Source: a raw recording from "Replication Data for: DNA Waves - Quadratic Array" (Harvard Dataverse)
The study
Cell-free polymer physics. Purified, fluorescently stained DNA solutions are driven by pressure through a square array of fixed micropillars and filmed. DNA length, concentration, buffer and pressure vary between recordings, so that their effects on the flowing DNA can be compared. Nothing is alive or enzymatically active.

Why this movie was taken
It is one of a pressure series; nobody chose it for what it shows, and it may be uneventful. Phage lambda DNA (48.5 kbp), 400 ng/µL in 5x TE with beta-mercaptoethanol (inferred 3%), at nominally 500 mbar; when pressure was switched on or off is unknown. Widefield fluorescence, 10x, probably mid-array. Grey is DNA-bound dye (YOYO-1); brightness roughly follows local DNA amount and illumination. The dark lattice is pillars (pitch about 18 µm); channel walls are also dark. Single molecules are not resolved. About 1.60 µm/pixel, field about 819 µm (inferred). 225 consecutive raw frames, 21.0 ms apart, exposure 19 ms, 4.23 to 8.95 s of a 120 s recording. Contrast is fixed within this movie (gamma 0.8) but not comparable with others. Flow direction is not recorded, and fluid can pass several pillars between frames, so apparent motion may mislead.

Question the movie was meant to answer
How is the DNA distributed across the pillar array under this pressure, and does that distribution change over time?

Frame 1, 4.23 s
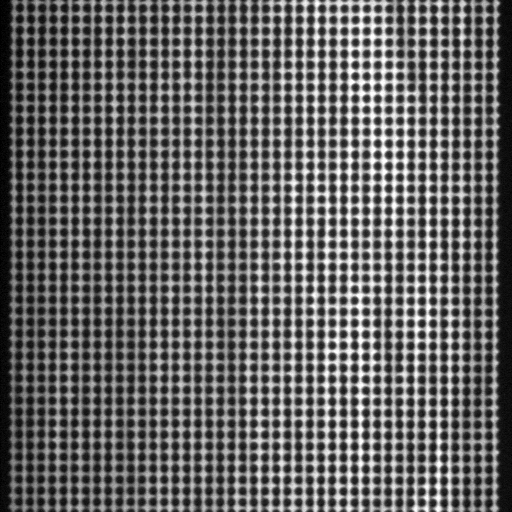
The system is a crowded solution of lambda DNA pushed through a square forest of fixed pillars. Each molecule is a flexible chain, about 16 µm in contour length before dye lengthens it, that coils to roughly a micrometre at rest. At 400 ng/µL these coils overlap about four- to eightfold, by published estimates of the overlap concentration [PMC10893274, PMC6465312], so neighbouring chains impede one another and the solution is viscoelastic. In flow, chains are expected to stretch as fluid squeezes between pillars and recoil where it widens. If they cannot relax before the next gap, elastic stress can build up and, in other polymer solutions, destabilise flow even with negligible inertia. The pressure series asks whether such coupling leaves the DNA evenly spread or redistributes it.

Here DNA fills every gap from wall to wall, yet it appears unevenly distributed. YOYO-1 signal is stronger in the right half, in patches and streaks a few pillars wide, beside dimmer lanes. Broad brightening could partly be illumination, but abrupt steps between neighbouring lanes and a ragged, slanting bright zone probably reflect local DNA amount. The elongation of many streaks parallel to the side walls fits flow along that axis, with its sense unknown. One frame cannot show whether this pattern is steady, travelling or still forming.

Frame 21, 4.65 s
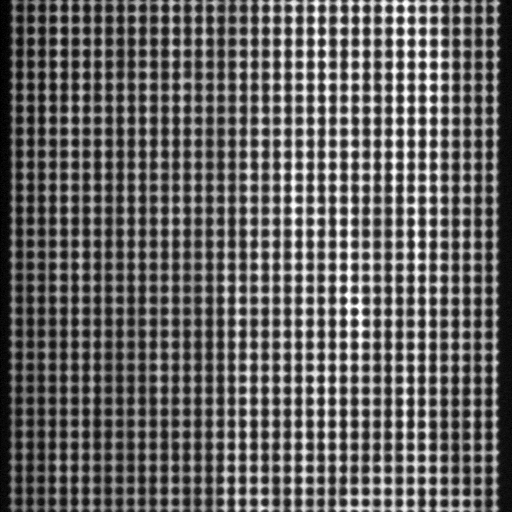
The DNA redistributes within 0.4 s, so this pattern is not steady. The DNA-rich zone keeps its place in the right half, but at the upper end its slanted outer edge shifts by about four or five pillars toward the nearer wall, as a slanted band carried along the channel would. At about 4.4 s a rich streak a few lanes wide enters at the lower end near mid-channel and climbs some twenty pillars by 4.65 s, roughly 1.5 mm/s. From about 4.55 s a broader rich patch also enters at the lower end, near the nearer wall.

The dimmer half is not still. Signal there ripples about three times a second, neighbouring lanes alternating, and the crests run down the array at about 1 mm/s, opposite to the climbing streak. Alternation between adjacent lanes rules out a lamp or pump pulse. It fits DNA in the spaces between successive pillars swinging from side to side, since chain orientation in matching arrays switches between left and right [PMC10893274].

Diffusion is far too slow: in dilute solution a lambda coil would need hours to wander this far, and crowding slows it further. Flow must be carrying DNA in, probably upward.

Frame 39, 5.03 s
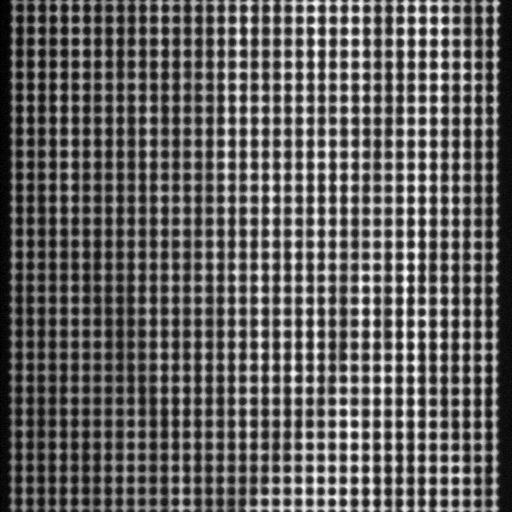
DNA-rich solution near the lower end now forms one oblique band, which advances lengthwise through the array behind a DNA-poor gap. Its slanting front climbs about two pillars every 60 ms, near 0.6 mm/s, while its crossing at the field's lower end moves about six lanes toward mid-channel. The band entered near the wall, so its crossing sweeps steadily inward as later parts of the same slanted front arrive.

From about 4.9 s a fainter, mirror-slanted front appears in the dimmer half near the lower end, leaving a DNA-poor V between the two. Opposite slants in one flow argue against a uniform sideways drift imposed by the lattice.

Fine lane-parallel streaks climb the same lanes much faster, at about 2.5 to 3 mm/s. These streaks are probably carried by the fluid, which would then run up the array and overtake the bands. The bands would be slower waves travelling through the flowing DNA rather than parcels carried with it. That suits an elastic instability acting on concentration. A concentration pattern set upstream and merely carried along should move at the streaks' speed, although an upstream disturbance could still trigger the bands.

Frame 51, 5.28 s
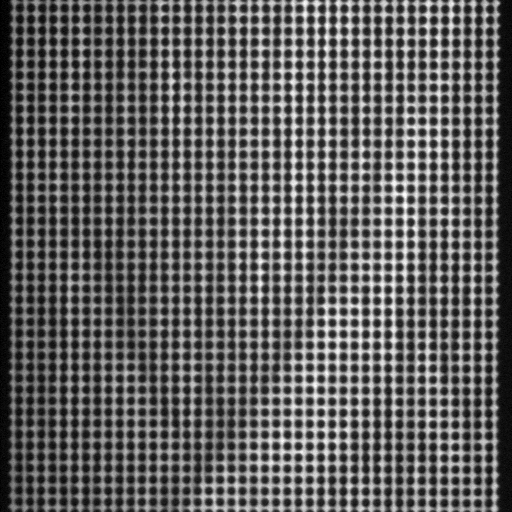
The DNA-rich band advances as one coherent oblique front, so concentration is organised over tens of pillars rather than fluctuating gap by gap. In mid-zone lanes its front climbs about eight pillars in 0.25 s, near 0.6 mm/s, while its lower crossing moves about five lanes toward mid-channel. A DNA-poor margin stays just ahead, so the boundary remains sharp. The fainter mirrored front in the dimmer half climbs too, keeping its own poor margin, so the V between them deepens.

DNA also appears differently arranged within the unit cells. In dim streaked lanes, spaces between successive pillars along the channel are darkest; inside the bands those spaces fill, more strongly than the open throats brighten. In matching square arrays, dark, low-DNA regions form in these same spaces, each holding two vortices that accumulate and shed DNA [PMC10893274]. The bands are therefore probably places where many unit cells refill together. Optical blur here prevents seeing the vortices directly.

The band's speed is a pattern speed, well below that of the fine streaks in the same lanes.

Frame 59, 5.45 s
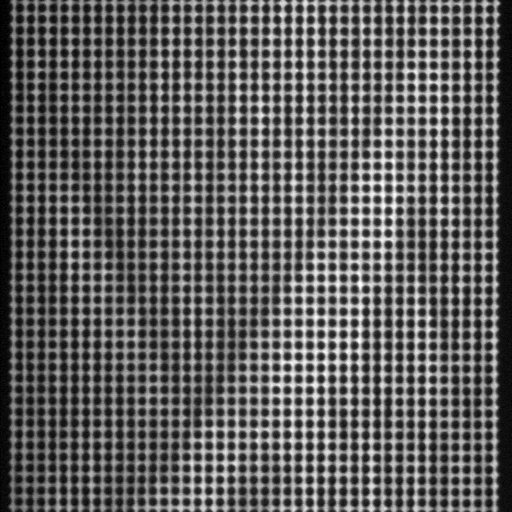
The DNA-rich band now shows a rear as well as a front, so it is a finite oblique band passing through the array. It climbs about six pillars in 0.17 s in mid-zone lanes, still near 0.6 mm/s. A stepped rear edge climbs in the same sense, leaving lanes where the spaces between successive pillars are dark again. The filling of unit cells is therefore reversible and travels with the band, as expected if depleted pockets are repeatedly flushed and re-form.

The mirrored band in the other half has become distinct: narrower, with its own dark margin ahead, and climbing more slowly, near 0.4 mm/s. In related arrays of circular pillars, concentration waves take two mirrored orientations with equal probability [PMC10603618]. Both slants here belong to one upward-travelling pattern, so they probably reflect the same elastic instability choosing either orientation and coupling neighbouring lanes. A chevron imprinted by upstream supply would have to travel with the faster streaks, which these bands do not.

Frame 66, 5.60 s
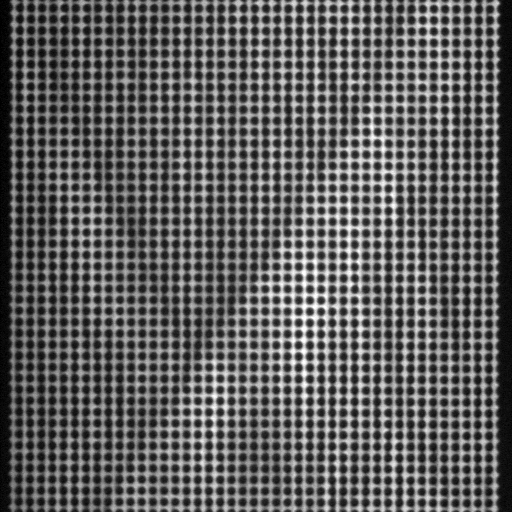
The two oblique DNA-rich bands are meeting near mid-channel. The main band climbs about five pillars in 0.15 s, still near 0.6 mm/s, and the mirrored band converges on it. A compact lobe brightens around their meeting point, filling the spaces between successive pillars more strongly than the main band does farther up. The main band remains continuous through this lobe, so the lobe is better read as the bands reinforcing each other than as the main band breaking apart. Behind the front, a DNA-poor pocket enters from the lower end between the lobe and the main core.

The core itself also grows brighter over several lanes. Squeezing incompressible fluid sideways cannot raise concentration, so either richer solution has arrived along those lanes or filled in around the pillars, or DNA is migrating relative to solvent. Stress-driven migration has been proposed for entangled polymer solutions [PMC6473764], but here it is a guess.

The DNA-poor V persists ahead of both bands, suggesting organisation across many lanes.

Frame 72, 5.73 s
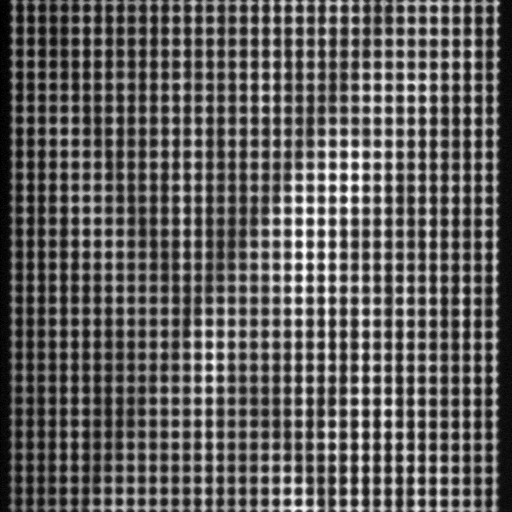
The two oblique DNA-rich bands now cross, making an X. The lobe at their crossing climbs about five pillars in 0.13 s and the main band about four, both near 0.6 to 0.7 mm/s, so core and lobe belong to one pattern and do not travel at separate speeds. The lobe stays in the same lanes near mid-channel as it climbs.

The new DNA-rich patch entering at the lower end, behind the DNA-poor pocket, lies in line with the mirrored band on the far side of the crossing. That band therefore appears to have passed through the main one and kept its slant. Waves can cross and reinforce in this way; two parcels of carried solution could not occupy the same lanes and emerge intact. The crossing itself is visible, the wave reading an inference.

The DNA-poor margin ahead of the main band climbs with it, and the mirrored band keeps its strength, so the V between them persists.

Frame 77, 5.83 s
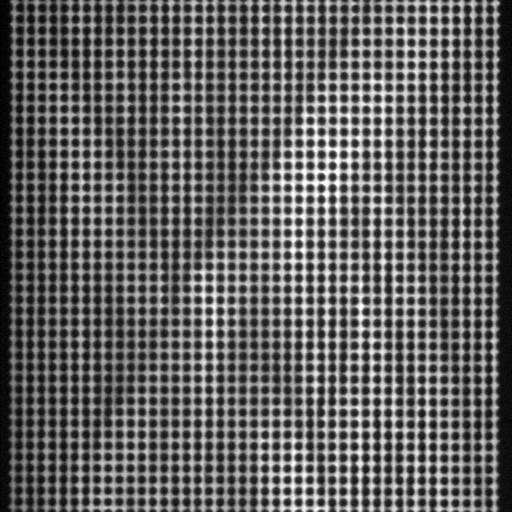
The crossing DNA-rich bands travel on together, so the X is carried up the array with little change of shape. The main band climbs about four pillars in 0.10 s and the lobe at the crossing about three, both within 0.5 to 0.7 mm/s and consistent with the steady pace so far.

Below the crossing, the two limbs now diverge. The main band's lower limb reaches well into the dimmer half, its lower-end crossing now only about eight lanes from that wall, while the mirrored limb extends under the core toward the nearer wall. The DNA-poor pocket lies between these limbs, so it belongs to the X rather than being a separate parcel. Above the crossing, the V stays poor in DNA.

Spaces between successive pillars fill along every limb and are dark between them, so each unit cell empties and refills as limbs pass. Coordination of many lanes along both slants fits elastic coupling between neighbours.

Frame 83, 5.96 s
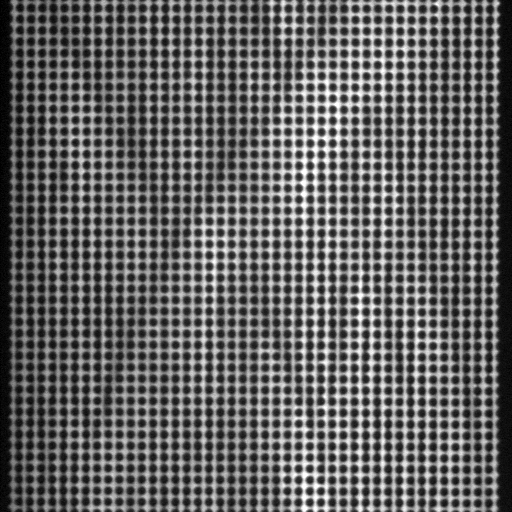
The crossing DNA-rich bands keep climbing at an unchanged pace. The main band advances about four pillars in 0.13 s and the lobe at the crossing about five, 0.6 to 0.7 mm/s, with no sign of a shared slowing. The lobe also keeps nearly the same filling between pillars, so contrast is not being lost to mixing on this timescale.

Behind the main band, a second mirrored band becomes visible in lanes close to the nearer wall, thin and slanting toward that wall. At the lower end, the mirrored limb below the crossing now shows as narrow rich streaks on the core's side, while the pocket between the limbs stays poor. Mirrored bands have thus arisen in more than one place, suggesting that either slant can form wherever the flow is unstable.

A small rich patch appears at the upper end, ahead of the core, without a visible band climbing into it. It is probably a fast streak carried along its lanes, because single streaks can cross many pillars between samples.

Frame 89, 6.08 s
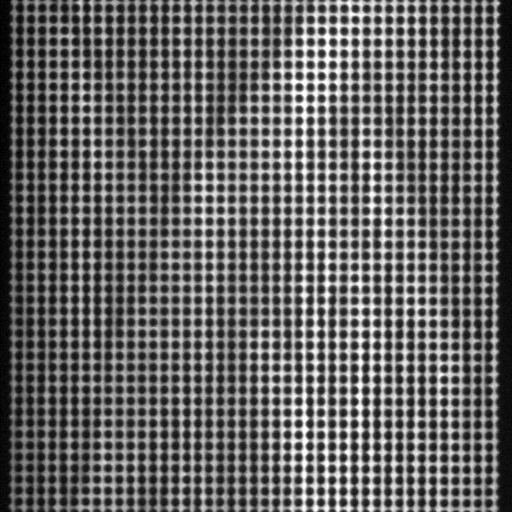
The DNA-rich main band keeps travelling up the array, and the near-wall mirrored band strengthens behind it, so the rich zone now has two oppositely slanted flanks. The main band and the lobe each climb about four pillars in 0.13 s, near 0.6 mm/s, and the DNA-poor margin ahead climbs with them. The small patch at the upper end disappears as this margin arrives, as expected if it was carried out, although fading is possible.

A DNA-poor margin leads the near-wall band too, so the zone resembles an arrowhead pointing along its travel, beside the persisting V. This zigzag fits elastic waves of both slants; faster central lanes carrying rich solution ahead could also make an arrowhead, but would not explain bands that cross and continue.

Below the crossing, the mirrored limb joins long, lane-parallel rich streaks on the core's side. Those streaks lie mainly in the open throats, whereas the bands show in the spaces between pillars, so carried DNA and the travelling refilling are partly separate signals.

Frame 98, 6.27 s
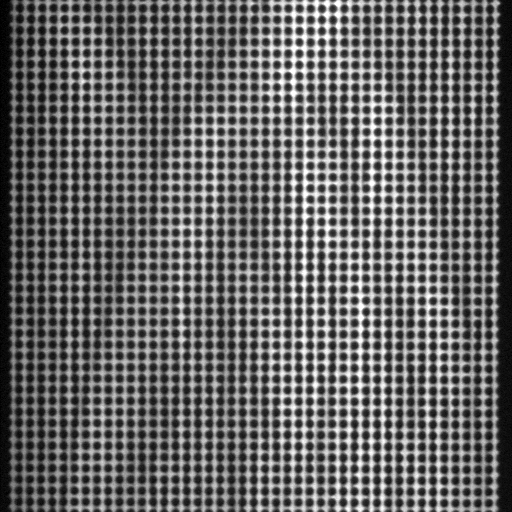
The DNA now forms a zigzag across the channel. The V-shaped DNA-poor margin toward the dimmer half persists with the mirrored rich band still strong on its far side, while the near-wall band, with its own poor margin, slants toward the nearer wall. Speeds differ by lane: the main band climbs at about 0.5 to 0.65 mm/s near mid-channel, nearer 0.4 mm/s in lanes toward the dimmer half, and the near-wall band at about 0.3 to 0.4 mm/s. The main band's lower limb therefore steepens and its lower-end crossing almost stops moving sideways. A change limited to some lanes argues against a uniform drop in driven flow.

The DNA-poor pocket between lobe and core seems nearly stationary because it lies between two diverging limbs, the main band and the mirrored limb below the crossing. It is an untouched gap in the pattern and not a packet held in place. Rich streaks upstream of the core fade at the lower end, within the travel time expected of fast-carried solution.

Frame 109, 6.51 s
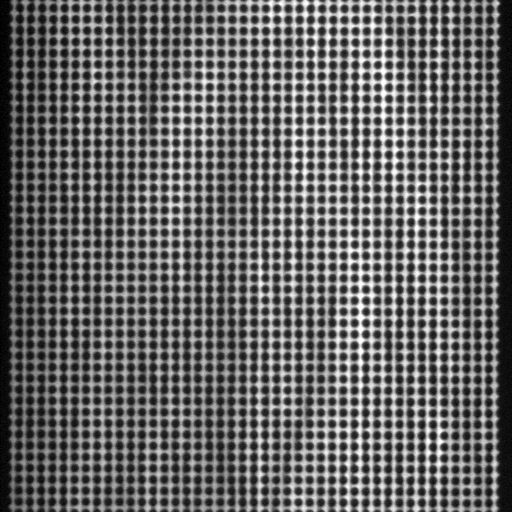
The DNA-rich core has largely left through the upper end, and its contrast is not fully replaced from behind. Former core lanes become more even, while the strongest YOYO-1 signal now lies in the narrower mirrored band along the nearer wall and in the main band's lower limb, which crosses the dimmer half. The limb climbs about six pillars in 0.23 s, near 0.45 mm/s, and the near-wall band about four, near 0.3 mm/s. Both are slower than the main band was at mid-channel, yet fine streaks still climb the lanes several times faster, so the slower bands need not mean slower fluid.

Between the two limbs, lanes near mid-channel stay poor in DNA as a lengthening trough. The limbs diverge on either side, so this is probably the same gap in the pattern, opened further. The V weakens as the mirrored band in the dimmer half begins to pass out at the upper end, so the zigzag is transient, lasting as long as its crossing bands remain in the field.

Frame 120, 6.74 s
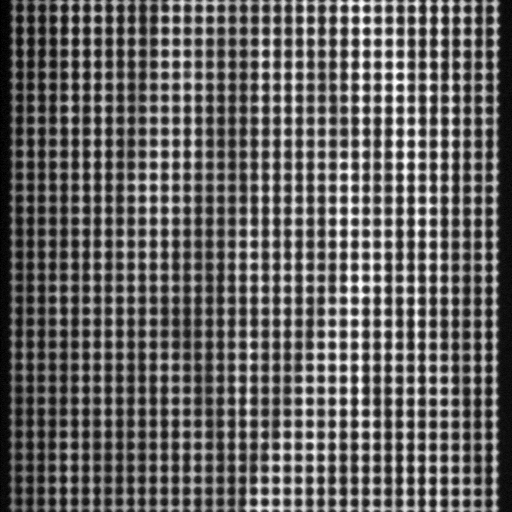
A second DNA-rich band with the first band's slant climbs through the array. Its front gains roughly five to eight pillars in mid-zone lanes within 0.23 s, near 0.4 to 0.7 mm/s, while its crossing at the lower end moves about four lanes toward mid-channel. Behind the front, signal again fills the spaces between successive pillars, with a DNA-poor margin just ahead.

The trough between the bands now reaches nearly to the upper end, while its lower portion shifts and breaks up as the second band advances into it. The first band's lower limb meanwhile moves a lane or two toward the dimmer half and up, as a passing slanted band would, and the near-wall mirrored band is carried out upward.

The second band passes a given lane about 1.4 to 1.8 s after the first, with the same slant and the same filling of unit cells. That suggests a preferred organisation, probably elastic waves coupling lanes, but two passages do not establish a regular period, nor show what starts each band upstream.

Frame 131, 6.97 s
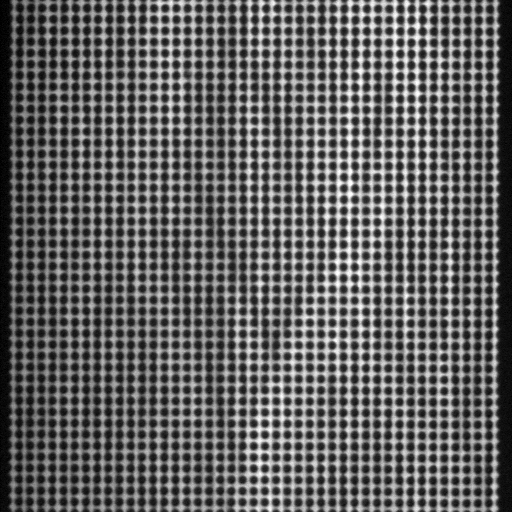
The second DNA-rich band continues up the array, but its trailing part steepens from oblique toward lane-parallel. In mid-zone lanes the front gains about five or six pillars in 0.23 s, near 0.4 to 0.5 mm/s, while its lower-end crossing moves only a lane or two. A rigid slanted band would have kept crossing toward mid-channel, so the band has changed shape, as the first did when its lower limb steepened.

From about 6.84 s the band's lower part brightens strongly in lanes near that crossing and lengthens upward. In the spaces between pillars it stays one continuous band rather than dividing. Ahead of it, in the poorer mid-channel region, several thin mirrored bands run in parallel a few lanes apart, separated by narrow DNA-poor lines. Closely spaced mirrored bands beside a broad one suggest an instability acting at more than one scale, plausibly through elastic stress.

The first band's limb shrinks toward the upper end, while poorer solution still occupies many of the lanes between it and the second band.

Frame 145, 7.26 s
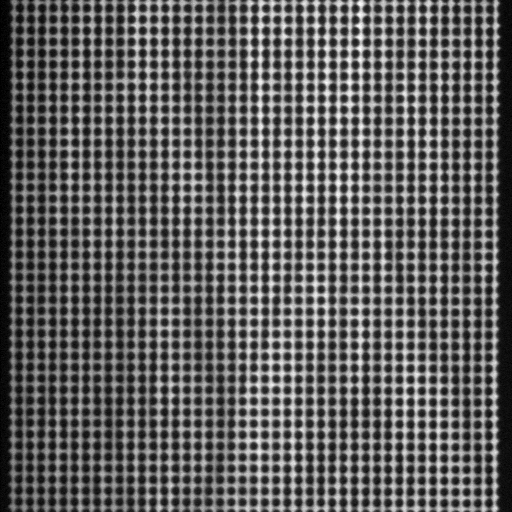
The second DNA-rich band slows and steepens, while the open throats fill with lane-parallel streaks. In the spaces between successive pillars it remains a short oblique band in the lower half of the field, climbing only about four pillars in 0.29 s, near 0.25 mm/s, its crossing shifting by about two lanes. The pattern thus has not lost its slant; the streaked look comes from DNA in the throats.

A narrow rich patch ahead of it, in lanes near mid-channel, extends upward by roughly ten pillars in about 0.15 s, near 1.2 mm/s or faster. That is several times the band's pace, so it is probably fluid-carried DNA. By about 7.1 s patch and core join, and the inner boundary appears almost straight along the channel.

The bright core dims and narrows. Behind it, near the lower end, the spaces between pillars become markedly poor in DNA, so the band still has a rear. Thin mirrored bands persist ahead of it. Lane-to-lane coordination is therefore weaker in the throats but still present around the pillars, perhaps because carried streaks and refilling waves obey different speeds.

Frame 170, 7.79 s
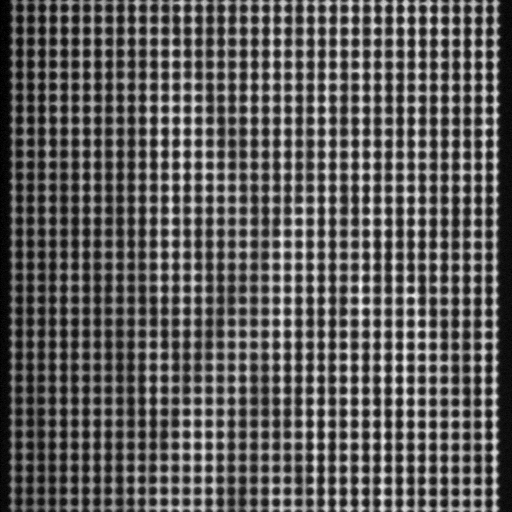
The second DNA-rich band advances again, and its slant becomes plain once more. It can be followed without a break from the preceding frames: its crossing at the lower end moves from about lane 19 near 7.3 s to lane 15 by 7.65 s, passing into the dimmer half, while its front climbs at roughly 0.3 to 0.45 mm/s. This is therefore the same band renewed, not a third one. A band can slow, steepen and then move on, as expected for an instability without a fixed clock.

Behind it, poorer solution enters from the lower end and empties the spaces between pillars over many lanes. Farther ahead, the rich patch in the dimmer half is a mirrored band, slanting the opposite way and meeting the second band near mid-channel by about 7.6 s. Together they make another, weaker X. Repeated meeting of mirrored bands near mid-channel fits elastic waves coupling lanes.

The main zone toward the nearer wall carries mostly lane-parallel streaks in the throats, with little filling between pillars.

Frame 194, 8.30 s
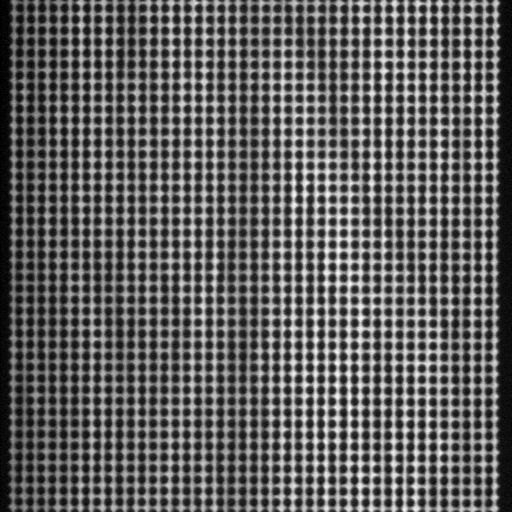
The DNA-rich pattern changes slant. The second band fades in the lower part of the dimmer half, losing most of its filling between pillars by about 8.2 s, and the mirrored band ahead of it passes out at the upper end. From about 8.1 to 8.2 s a new, mirror-slanted front appears toward the nearer wall, with a narrow DNA-poor margin ahead of it. It climbs at roughly 0.4 mm/s along its lanes and extends across about fifteen lanes by 8.3 s. Its slant matches the near-wall band of about 6.1 s, so opposite slants recur while travel stays upward, as elastic waves of either orientation would.

Behind this front, a compact rich core gathers in the throats and shifts a lane or two toward mid-channel. The dimmer half carries weaker, more evenly spread streaks, probably by carriage out and mixing.

Between the halves, poorer solution lengthens from about 7.8 s into a nearly straight trough three or four lanes wide. A trough so parallel to the lanes is probably poorer fluid delivered along them, unlike the oblique bands.

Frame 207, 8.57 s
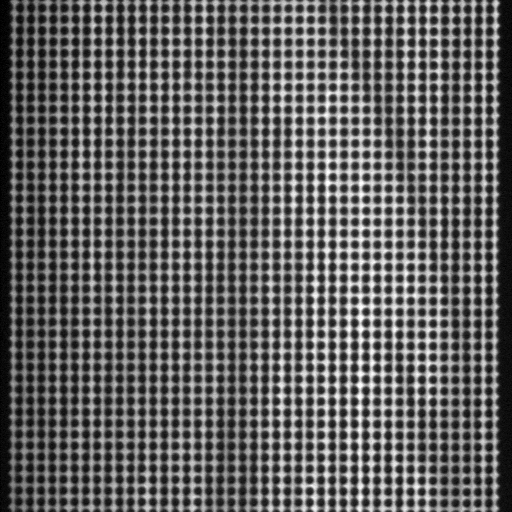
The DNA-rich zone now advances behind one coherent oblique front slanting toward the nearer wall, the mirror image of the first two bands' fronts. The DNA-poor margin ahead climbs about nine pillars along a given lane in 0.27 s, near 0.6 mm/s, while its crossing at a fixed height moves four or five lanes toward that wall. As before, a slanted band travelling lengthwise would produce this apparent sideways spread.

Behind the front, signal fills evenly around pillars across many lanes; ahead, the spaces between successive pillars stay dark. Filling therefore accompanies either slant, consistent with DNA-poor pockets being flushed wherever a rich front arrives. The compact core's contrast softens as this evenly filled region broadens, probably by mixing between lanes.

Poorer solution enters at the lower end near the wall, giving the zone a rear there. The trough and dimmer half change little. Mirrored fronts sharing one travel direction fit elastic lane coupling; fine streaks in the same lanes again outrun the front, so simple carriage of an upstream pattern fits poorly.

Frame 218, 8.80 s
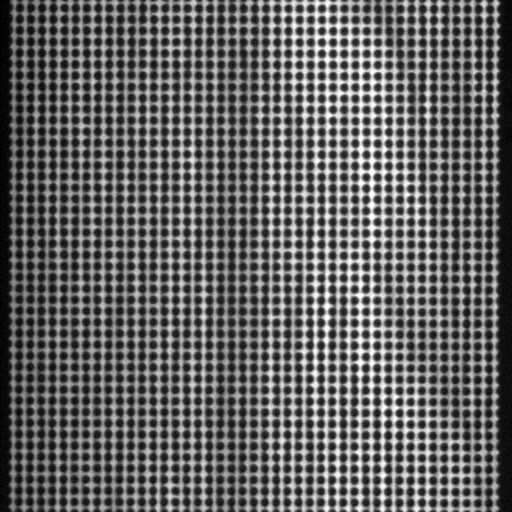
The DNA-rich zone becomes a finite band, and a second band with the same slant toward the nearer wall follows it. The first front climbs about seven to nine pillars in 0.23 s, near 0.5 to 0.7 mm/s, carrying its DNA-poor margin almost out through the upper end. Behind it, the poorer solution that entered near the wall climbs and widens into an oblique pocket, so lanes that had filled evenly around pillars lose signal between successive pillars again. From about 8.65 s another rich front begins to show behind this pocket near the lower end, becoming distinct by 8.76 s.

The two fronts lie roughly 20 to 27 pillars apart along a lane, so they would pass a given point about 0.5 to 0.9 s apart. Such repetition suits elastic waves coupling lanes, but two fronts do not establish a wavelength, and what starts each one lies outside the field.

The bright core elongates along its lanes. The near-central trough persists and deepens, so the division between halves outlasts the passing bands.

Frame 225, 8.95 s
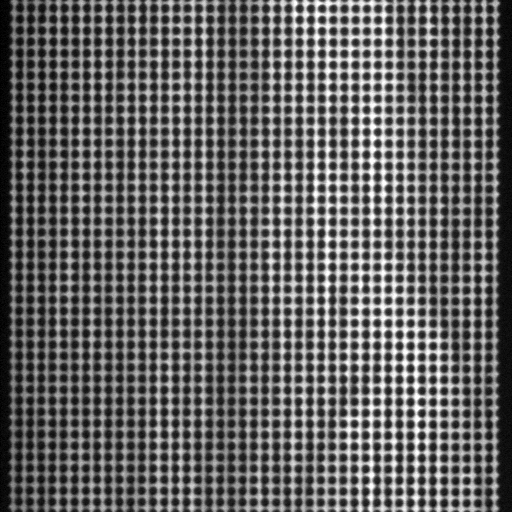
A second oblique DNA-rich band develops fully, so a mirrored front has now recurred with the same slant toward the nearer wall. Its front climbs about six to eight pillars along a lane in 0.15 s, near 0.7 to 1 mm/s, and its crossing at a fixed height shifts several lanes toward that wall. It may be faster than the first front, but the estimates overlap. Behind it, signal again fills around pillars; the DNA-poor pocket ahead climbs and narrows.

The core's streaks climb more slowly, about five pillars, while lanes on their mid-channel side dim near the lower end. Pattern speed thus differs across lanes, whether through unequal flow, refilling or wave motion.

The near-central trough persists. Overall, DNA remains unevenly distributed and keeps reorganising, without settling or a fixed rhythm. Elastic coupling between lanes fits best, because the bands are mirrored, can cross and continue, and lag far behind the streaks that the fluid probably carries. What triggers each band upstream is not shown.

